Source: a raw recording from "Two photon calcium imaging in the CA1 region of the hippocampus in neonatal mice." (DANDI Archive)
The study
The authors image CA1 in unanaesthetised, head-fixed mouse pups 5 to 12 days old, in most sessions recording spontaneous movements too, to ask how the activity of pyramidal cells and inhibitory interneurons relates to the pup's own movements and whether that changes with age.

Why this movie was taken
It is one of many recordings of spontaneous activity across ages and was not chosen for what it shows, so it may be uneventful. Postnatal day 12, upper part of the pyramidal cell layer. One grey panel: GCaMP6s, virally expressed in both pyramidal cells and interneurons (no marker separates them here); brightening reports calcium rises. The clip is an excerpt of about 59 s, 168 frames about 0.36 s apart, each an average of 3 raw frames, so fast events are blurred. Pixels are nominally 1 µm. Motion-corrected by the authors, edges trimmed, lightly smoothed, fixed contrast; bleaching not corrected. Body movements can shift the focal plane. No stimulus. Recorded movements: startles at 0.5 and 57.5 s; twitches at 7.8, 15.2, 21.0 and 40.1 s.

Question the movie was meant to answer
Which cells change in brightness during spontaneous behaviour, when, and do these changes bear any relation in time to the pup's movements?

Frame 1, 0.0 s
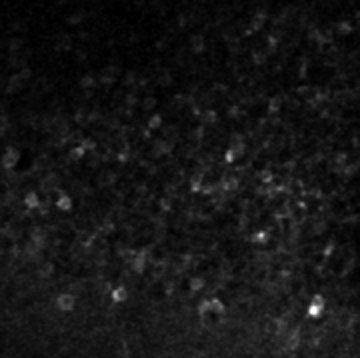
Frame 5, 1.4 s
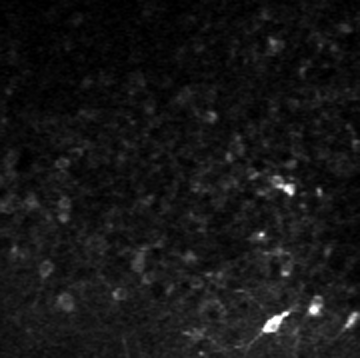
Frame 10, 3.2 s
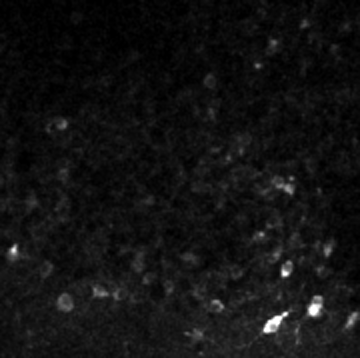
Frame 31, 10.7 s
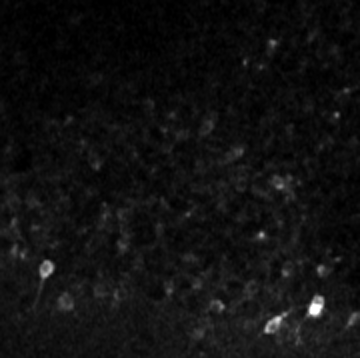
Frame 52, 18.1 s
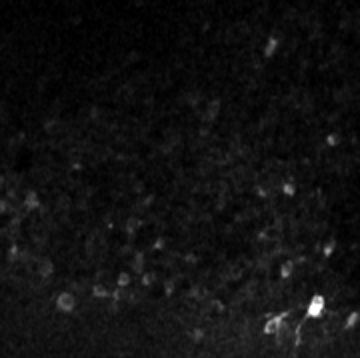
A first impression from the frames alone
Two sets of lower-margin structures seem to alternate in visibility: a network state or an axial shift. Seen: at 0.0, 14.9 and about 49 to 51 s the spindle cell is absent or soft and the patch's process is hard to see. At 0.0 and 14.9 s the broad arc-shaped soma shows instead, and a small profile below the patch shows faintly at 14.9 s and clearly at 49.1 to 50.8 s. A thin process at the margin shows near 31 to 33 and 50 to 52 s. When the spindle cell is crisp, the patch's process and often a spiky profile return. The earlier notes treated these separately. Inference: either two groups of cells alternate with brain state, or the margin moves slightly in depth. Three of these epochs (0.0, 14.9 and about 40 s) fall just before movements, so refocusing could exaggerate the spindle rises at 0.5, 15.2 and 40.1 s, but hardly those at 7.8 and 21.0 s. Slow in-place decay argues that calcium explains most of the spindle signal.

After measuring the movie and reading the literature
Margin cells switch by calcium, probably not refocusing
At the lower edge of a baby mouse's hippocampal cell layer, one cell and a few neighbours brightened around all six recorded movements and also without any, most likely from real cell activity rather than a change of focus, while the supposed opposite group is not a group.

First, what is missing: this movie has no static marker and no usable depth stack, so a shift of the focal plane cannot be ruled out directly. What follows is the weight of indirect evidence.

Half of the reported pattern is there. The spindle cell, edge cell, spiky profile and the process of the bright patch brighten and fade together (spindle-spiky 0.76, spindle-edge 0.66). The opposing set is not a set. The arc, small profile and thin process barely correlate with one another (0.01 to 0.24). The small profile and thin process follow the whole layer (0.64, 0.66); the arc follows nothing measured.

The spindle rose around 6 of 6 recorded movements, which no time-shifted version of its trace matched, and had four further sharp rises with no recorded movement. Those at 33 and 52 s were as large as the movement ones, so refocusing by movement cannot be the general cause. Smooth decays, solo events of the edge cell and upper lobe, a ring-shaped soma of steady size in 10 of 11 epochs and a spindle-like outline in all nine low windows (weakest at 0 and 50-52 s) favour calcium.

Against it: the spindle, spiky profile and edge cell rise nearly together, which a refocus could also do, though three-frame averaging hides short delays. The ring is smaller in the 0 s epoch, the patch core dips at three times, and background texture differs between epochs. Most of that texture follows layer brightness, but a residue shared between regions remains. A small focus change near movements may well be added.

In other movies the link is modest. Cells both rising after movement and opposed to the layer number 4 of 223 here, 6 of 272 and 3 of 248 in two other P12 movies, and 0 of 247 in one P8 movie, where 0.3 were expected. The age contrast is therefore untested.

I had suspected that these cells switch on as spontaneous layer rises end. Across three P12 movies, 3 of 4 movement-free layer peaks were followed by such a rise, but no movie reached significance (p 0.10, 0.16, 0.75), and two spindle rises follow no layer peak. I do not claim it.

What remains fits the source paper (PMC9363116): at P10-12 movement recruits interneurons. That these cells are interneurons, and why they act together, is inferred and untested. The finding is largely ordinary; a red marker and the full 12,500-frame recording would decide the rest.

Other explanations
1. Axial shift as main cause: about 8%. For: near-simultaneous rises, texture residue, smaller ring at 0 s, dips of the bright patch core at 0.7, 40.3 and about 51 s. Against: the core does not dip at 31-32 s though the spindle is equally low; solo events of edge and upper lobe; smooth decay; large rises with no recorded movement; a spindle-like outline persists in place.

2. Two groups strictly alternating with brain state: about 5%. The B structures are mutually near independent and the arc ignores both spindle and layer. No sleep or EMG measure in this clip.

3. Unresolved or other (for example a shared dendrite or neuropil signal linking group A): about 5%.

Add-ons compatible with the best explanation: a small, brief focus change near movements, about 35%; the spiky profile being part of the spindle cell's own arbor, about 30% (thin line at 1.4 s; half-rises together in 8 of 8). If so, group A is smaller than four.

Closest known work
Nearest, opened: PMC9363116, the source paper. Same: interneurons activated by movement at P10-12. Differs: grouped averages of identified cells; nothing found on these margin cells or on their rises without movement. Left as new: only an anecdotal description of one small group. This clip does not reproduce the pyramidal drop: layer mean after movement p 0.50 here, lower in 15974709 (p 0.019), not significant in 15974710 (p 0.19), raised at P8 (p 0.02).

PMC7318612, opened in part: z shifts of microns make one ROI dim and another brighten during running; larger structures change relatively little. It is the model for the artefact rival, shown for boutons in adult visual cortex.

PMC11844635, keyword search only (references returned; abstract seen): reciprocal pyramidal and axo-axonic activity around ripples. PMC7979482 could not be opened; only the title is known.

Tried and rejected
Depth reference from the same pup's lower plane: large templates agreed near dy -93, dx +3 (scores about 0.2) for B epochs, 80-px tiles scattered; rejected. Quiet-pixel clustering as proof of a shift: mostly layer brightness, residue kept as counter-evidence. Patch core as depth gauge: clipped (median 69% of pixels). In-plane blur as positive control (sigma 2 px gives ring 219 px, nucleus/peak 0.87): only a loose stand-in for a z shift, and the low epochs moved the other way. My earlier claim that group members start up to a second apart is narrowed: true of the edge cell in 1 of 8 cycles beyond one frame, and of the patch process and upper lobe more often, some on small noisy rises. My earlier claim that group A ends layer rises is withdrawn.

Could processing produce it? Averaging three raw frames (0.36 s) blurs onset order and can create apparent simultaneity. Clipping flattens the patch core, and up to 32% of the spindle's pixels at peak, distorting amplitudes and possibly fitted decays. The authors' correction is lateral only, so a z shift would pass through. The 59 s excerpt, not chosen for content, gives only 5 low epochs and 6 movements. None of these would by itself create a near-tenfold spindle change.

